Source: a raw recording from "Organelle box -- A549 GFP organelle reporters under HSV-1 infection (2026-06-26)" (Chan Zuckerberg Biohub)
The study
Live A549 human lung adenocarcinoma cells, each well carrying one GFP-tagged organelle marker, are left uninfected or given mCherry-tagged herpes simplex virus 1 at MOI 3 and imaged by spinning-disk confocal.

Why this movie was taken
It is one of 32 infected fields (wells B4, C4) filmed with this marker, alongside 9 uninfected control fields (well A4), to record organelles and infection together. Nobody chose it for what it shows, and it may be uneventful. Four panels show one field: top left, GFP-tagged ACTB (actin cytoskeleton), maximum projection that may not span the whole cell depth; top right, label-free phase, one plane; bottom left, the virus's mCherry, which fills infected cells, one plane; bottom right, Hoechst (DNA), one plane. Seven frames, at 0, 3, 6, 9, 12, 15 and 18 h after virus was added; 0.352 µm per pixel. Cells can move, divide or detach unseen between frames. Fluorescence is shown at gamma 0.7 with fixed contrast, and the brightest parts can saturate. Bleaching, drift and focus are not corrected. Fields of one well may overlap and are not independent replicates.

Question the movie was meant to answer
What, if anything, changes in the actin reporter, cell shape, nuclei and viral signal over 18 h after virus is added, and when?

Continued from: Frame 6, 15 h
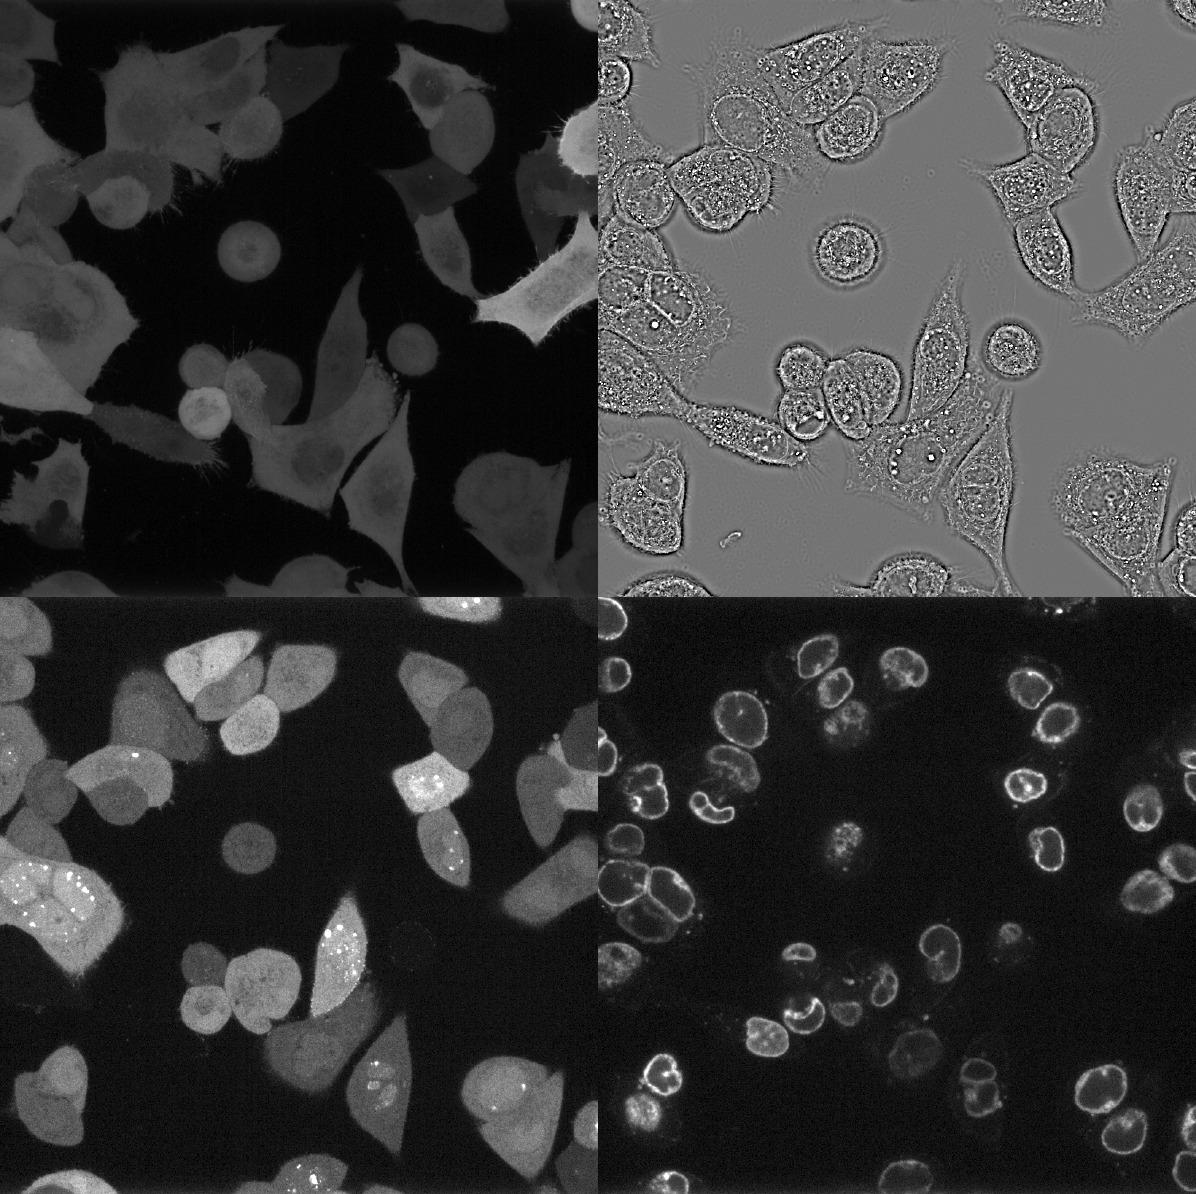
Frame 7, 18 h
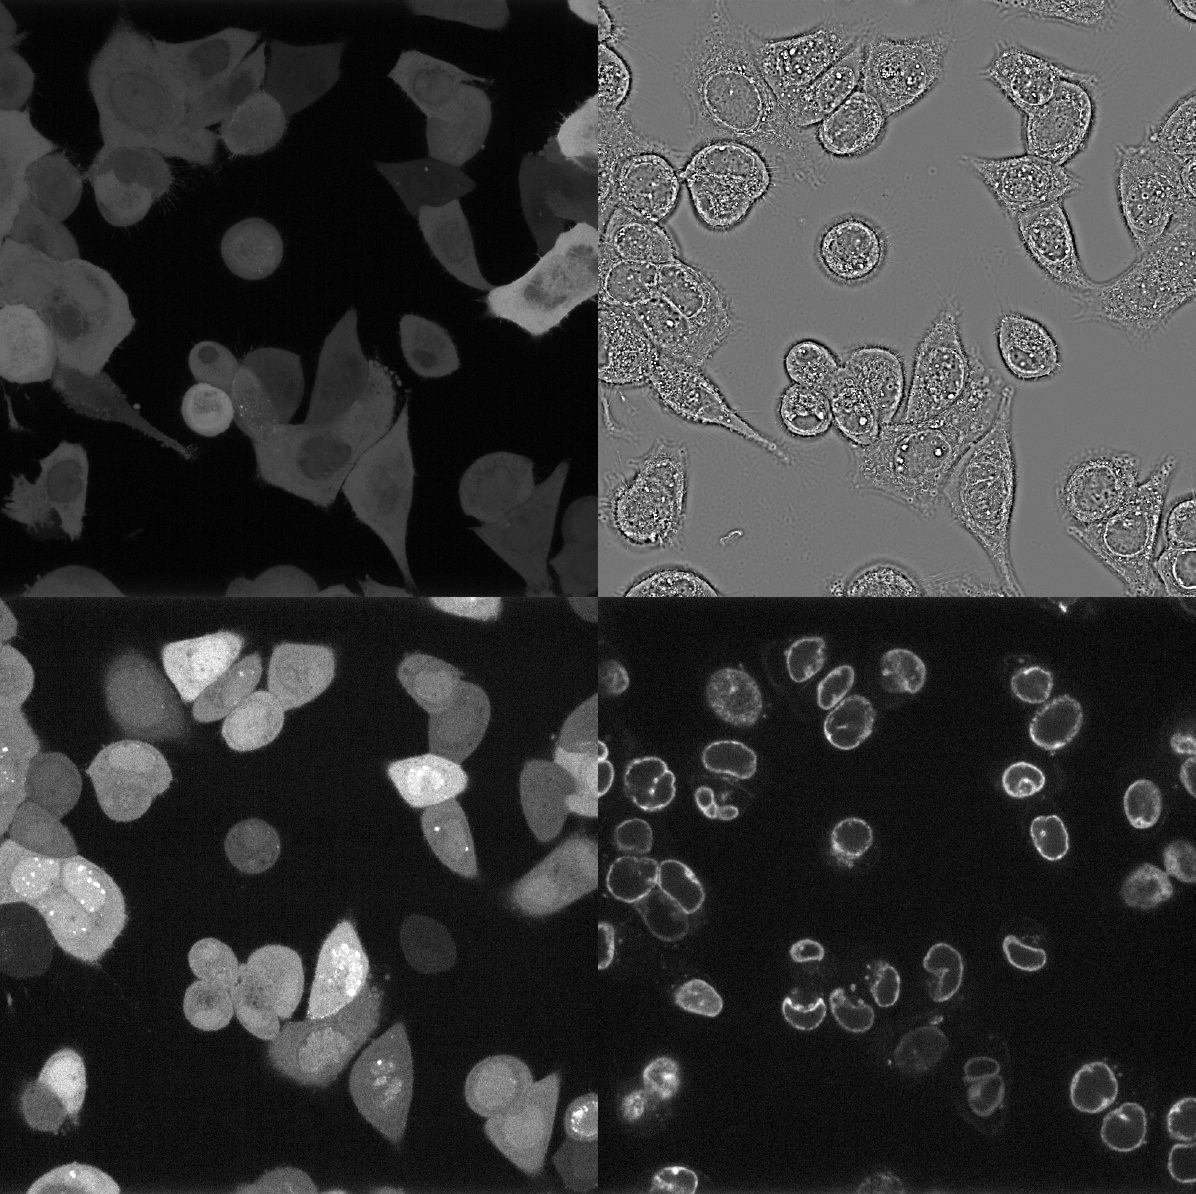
Infection is reaching nearly all the remaining holdouts, and the field shows little sign of cell loss. The small round cell that was barely detectable is now weakly mCherry-positive and lemon-shaped, with a clear DNA rim. The upper-group and isolated round cells again show DNA rims, so their clumped look was probably focal and not late damage.

The GFP-bright holdout has turned faintly positive, rounded and developed a DNA rim. Its neighbour remains negative, with a filled nucleus, and has shifted roughly 25 µm toward the holdout, trailing a long tail, probably through slow migration.

In the upper enclosed pair mCherry has nearly equalised but GFP still differs, suggesting the inner cell's expression caught up without fusion. In the lower-left pair the formerly enclosed cell is now several times brighter than its partner, so late onset does not mean low output and their contents have not mixed.

In the flat cell and the elongated cell above it, mCherry now concentrates in the nucleus, with large clusters in the latter, consistent with maturing replication compartments. GFP-actin remains diffuse, without evident collapse, but it is about a quarter dimmer than at 0 h, against 5–13% in uninfected fields, and many nuclei remain nearly as bright as the cytoplasm. Lower host protein output in infected cells could explain the dimming.

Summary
HSV-1 converts the host nucleus into a site of viral DNA replication, while actin maintains the cortex, protrusions and adhesions that set A549 cell shape. At 0 h, the cells formed a loose, spread sheet with filled nuclei and no mCherry. By 3 h they had retracted, and by 6 h many were spheres with retraction fibres, with cell cover down from about 74% to 45% of the field. The nuclear count stayed near 40, so retraction, not cell loss, opened the gaps. In three uninfected fields the cells stayed flat and kept dividing, and cover rose to about 80–90%. mCherry was barely detectable at 3 h, weak in many cells at 6 h and in most by 9 h, then rose until 18 h as late cells joined. DNA moved into thin rims around dark interiors, suggestively at 3 h and clearly from 6 h, as expected of growing replication compartments [PMC6832731]. From 9 h, several infected cells spread again, but cover stayed below half. GFP-actin stayed mostly diffuse, with no visible collapse. It dimmed by about a quarter by 18 h, against 5–13% in the uninfected fields, so bleaching alone is unlikely; reduced host expression could explain it. It also lost much of its exclusion from nuclei by 6 h.

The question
The movie answers most of this. Viral signal and nuclear change are clear: mCherry is absent at 0 h, widespread but weak at 6 h and strong at 9–18 h, while DNA rims mark about two-fifths of nuclei at 6 h and around 60% later, often where mCherry is still faint. Rims stay rare in uninfected cells. Cell shape also changes clearly, with rounding at 3–6 h and partial, local respreading at 9–15 h. Two other infected fields, one in another well, rounded in the same way and uninfected fields did not, so the rounding goes with the virus or its inoculum. It starts before mCherry is detectable, and which viral step causes it is unresolved. The actin reporter shows redistribution to spikes and retraction fibres, dimming, and a nuclear-to-cytoplasmic ratio rising from about 0.5 to 0.85–1. Cytoplasm stacked over nuclei in round cells inflates that ratio, but it also rose in some cells that stayed attached. Diffuse GFP could hide filament changes. Three-hour gaps limit timing and cell tracking.

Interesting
1. Rounding was partly reversible: several round cells at 6 h had spread or elongated by 9 h as mCherry rose. Adhesion may recover from an early infection response. I am confident of the reversal and that uninfected cells do not show it, not of the mechanism. Test it with mock inoculum, UV-inactivated virus and a live adhesion marker.

2. Infection onset varied widely. At least eight cells were dark at 9 h. The GFP-bright holdout was barely above background at 15 h and positive with a DNA rim at 18 h, while its neighbour stayed negative with a filled nucleus. One late cell overtook its early neighbour several-fold by 18 h. This could reflect low dose, silenced genomes or spread from neighbours. The delay is fairly certain; its source is not. Test it with viral-genome labelling and neutralising antibody added after entry.

3. mCherry formed puncta from 6 h, then became enriched in some nuclei by 12–18 h. It may mark viral protein gathering at replication or assembly sites. Enrichment is clear in a few cells, its identity uncertain. Test it by identifying the tagged protein, co-staining ICP8 and capsids, and blocking viral DNA synthesis.

4. One cell probably divided by 3 h, but at 6 h it was a single cell with two nuclei, both rimmed by 9 h. Failed cytokinesis or fusion of the daughters could explain it. I saw no later mitosis here, whereas uninfected cells kept dividing. Test it with a membrane marker and shorter intervals.

